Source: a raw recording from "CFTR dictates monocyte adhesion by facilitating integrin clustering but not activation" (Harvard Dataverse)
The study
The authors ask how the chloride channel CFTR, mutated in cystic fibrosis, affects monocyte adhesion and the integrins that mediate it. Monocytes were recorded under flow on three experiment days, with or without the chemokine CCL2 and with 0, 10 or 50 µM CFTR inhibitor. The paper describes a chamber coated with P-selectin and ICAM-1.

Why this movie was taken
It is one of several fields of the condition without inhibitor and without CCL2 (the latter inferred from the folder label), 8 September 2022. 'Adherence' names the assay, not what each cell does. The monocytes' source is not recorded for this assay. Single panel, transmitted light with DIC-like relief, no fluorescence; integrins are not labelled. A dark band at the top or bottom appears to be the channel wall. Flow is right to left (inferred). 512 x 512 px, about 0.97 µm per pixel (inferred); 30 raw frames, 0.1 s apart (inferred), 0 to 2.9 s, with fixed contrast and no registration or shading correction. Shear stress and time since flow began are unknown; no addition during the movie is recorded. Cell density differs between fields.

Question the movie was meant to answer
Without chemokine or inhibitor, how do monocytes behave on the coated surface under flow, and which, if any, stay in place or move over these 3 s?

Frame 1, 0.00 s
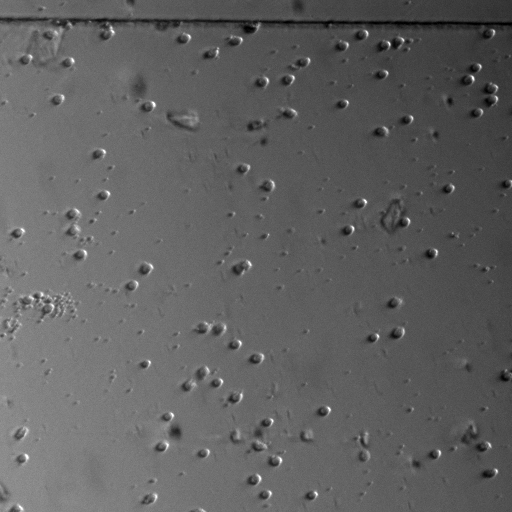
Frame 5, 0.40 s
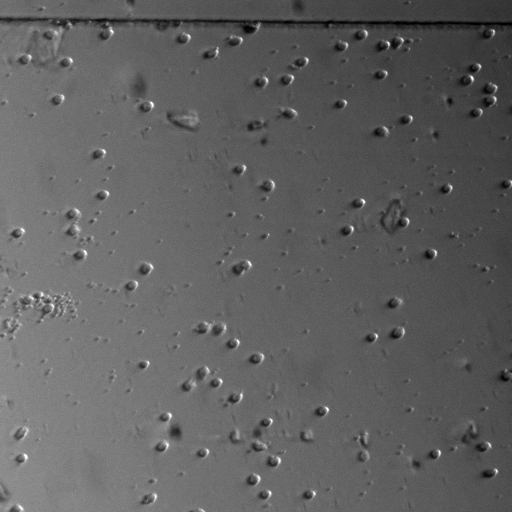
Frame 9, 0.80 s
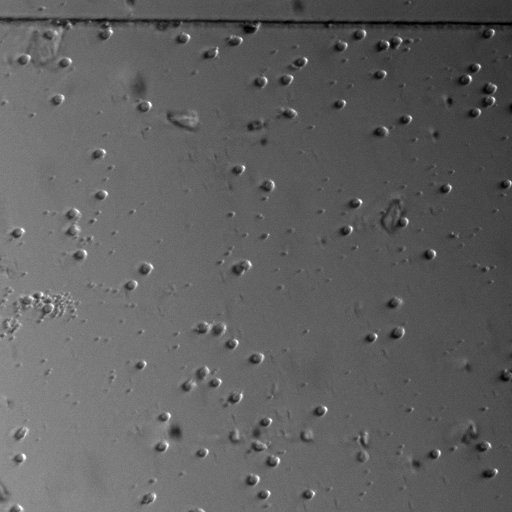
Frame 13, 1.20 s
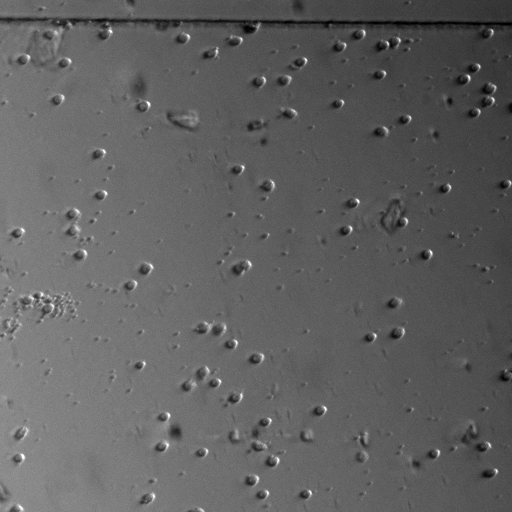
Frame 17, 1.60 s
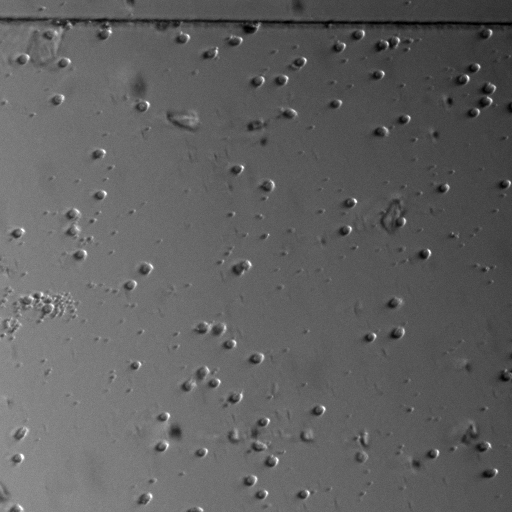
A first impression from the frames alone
Held monocytes seem scarce near the side wall, where drag should be lowest. Comparing first and last positions on the sheets, nearly every monocyte in the wall-side strip creeps downstream and only about three clearly stay fixed. Away from the wall, held and rolling cells are about equally common. In a flat channel, shear at the floor falls close to a side wall, so drag alone would predict more holding there. If the pattern survives counting, weak flow does not explain lasting hold. Patchy ligand coating, later arrival of the wall-side cells, or sorting of a less adhesive subset toward the wall become candidates. The strip was chosen after seeing the data, and the positions are coarse.

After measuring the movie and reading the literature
Rolling cells crowd the channel's side walls
Near the side walls of this narrow flow channel a smaller share of monocytes stays put (55 of 194, against 80 of 134 in mid-channel), mainly because rolling cells are more crowded there rather than because stationary cells are clearly scarcer.

What cannot be tested comes first: channel height, shear, coating and history are unknown, 3 s clips do not time capture or loss, and the source paper could not be opened. The cause below is therefore inferred.

What is seen is a lower held share near the walls. In the main movie 5 of 27 monocytes within 120 µm of the upper wall stay put, against 22 of 48 elsewhere, and frames 1, 15 and 30 agree. A sister field shows both walls about 500 px apart, so the lower part of the main frame is a second wall strip. By nearest wall the counts are 11 of 46 against 16 of 29. Over five CCL2-free fields they are 55 of 194 against 80 of 134. Leaving out the floor that suggested the idea, they are 35 of 114 against 47 of 78 (z=-3.8), but fields 5 and 50 µM alone do not reach significance (z=-1.8). The CCL2 field agrees in direction, 48 of 56 against 82 of 84. All fields come from one day, and field 6 shares floor with the main movie.

Densities change the meaning. Rollers are 2.7 times denser near walls (139 against 54 cells, p=7e-11), while held cells are 0.72 times as dense (55 against 80, p=0.07). In field 5 held cells are denser near walls, ratio 1.83, not significant. So dilution by rollers, rather than scarce holding, explains most of the low share.

Why rollers crowd the walls is open. Weak flow along the edges could capture and keep loosely bound cells. Rollers in the last 30 µm are slower in four of five fields, but faster in the 50 µM field. Slower rolling alone does not account for the crowding, since density times speed is also higher near walls; capture, survival or delivery must differ too. Uneven delivery is a live rival: with CCL2, held cells peak in mid-channel. Patchy coating is less likely, because both walls and different floor behave alike. Sorting by cell size is not supported. That mid-channel force promotes arrest is possible; mid-channel rollers pause more often (8 of 54 against 8 of 139), but loss of weak rollers predicts the same held-to-roller ratio.

The nearest paper opened reports white cells gathering at side walls of rectangular microchannels in whole blood (PMC2740820). What remains new is a rolling-versus-held count against wall distance. Its main use is practical: in these recordings the share of adherent cells depends on how near to a wall they are counted.

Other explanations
1. Uneven delivery of cells across the channel (about 25%, may add to the above). For: roller flux proxy rises toward walls; with CCL2 the held density peaks mid-channel (8.2 v 3.4-4.5 per 10^4 µm²), so delivery can be uneven; white cells marginate to side walls in shallow channels (PMC2740820). Against: the CCL2 field peaks in the centre and the CCL2-free rollers at the walls, so no single delivery map fits; that margination was in whole blood and fell in channels deeper than about 20 µm.
2. Patchy coating (about 10%). For: coating never imaged. In the floor shared by main and field 6, 13 of 19 held cells and 0 of 43 rollers are re-found in place, which shows persistence, not coating. Against: both walls and different floor behave alike.
3. Force-promoted arrest in mid-channel (about 10%; see novel case).
4. Sorting of a less adhesive subset (below 5%). For: held cells look larger (213 v 183 µm², AUC 0.81; 172 of 328 cells measurable). Against: size is unrelated to wall distance (rho -0.05, p=0.55), and distance predicts holding after size is included (OR 4.3 per 100 µm).
5. Later arrival of wall cells: untestable in 3 s.
6. Artefact or chance: unlikely for the fraction, but all fields are from one day and the strip was chosen after seeing data.

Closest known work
Nearest: PMC2740820 (passages read). Same: white cells accumulate at the side walls of rectangular microchannels, more at low shear. Differs: whole blood, channels mostly 12-100 µm wide and 10 µm deep, contact with the side wall counted. Left as new: held against rolling share of monocytes on the floor as a function of side-wall distance.
PMC5291781 (passages read): shear triggers and enhances calcium signalling in neutrophils on P-selectin without chemokine; no lateral position.
PMC9692129 (abstract only): P-selectin-induced beta2 integrin activation is force-dependent.
PMC5663538 (opened; none of the edge or width terms found): rolling persistence on selectins.
PMC13685610 (passages read): follow-up study by its own account; no wall-distance analysis in the passages returned.

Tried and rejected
Drift and duplicate frames. Speed cut 0.3/0.5/0.7 µm/s: pooled result stable, main upper strip not significant at 0.3. Assumed channel width 480/498/515 px: no change. Crowding within 30 px: no effect. Size sorting: see rivals. Dropping 0-30 µm: 40/132 v 80/134, effect stays. Excluding the floor that suggested the idea: stays. Slower rolling as the whole cause of the roller excess: rejected by the flux proxy. Mapping free-flowing cells: too few seen.
Raw data handling: frames are raw, single-plane and unaveraged, so projection or averaging cannot make the pattern. The 3 s excerpt can count a briefly paused roller as held; pauses are commoner in mid-channel (8/54 v 8/139), so this may exaggerate the contrast somewhat. In the overlap 8 of 11 core-held and 5 of 8 wall-held cells were still there in field 6, a later time (inferred) and not seconds-stamped. Very slow wall rolling would be miscounted as held, which works against the finding. Debris was excluded by eye and not blind; walls are estimated in tilted fields.

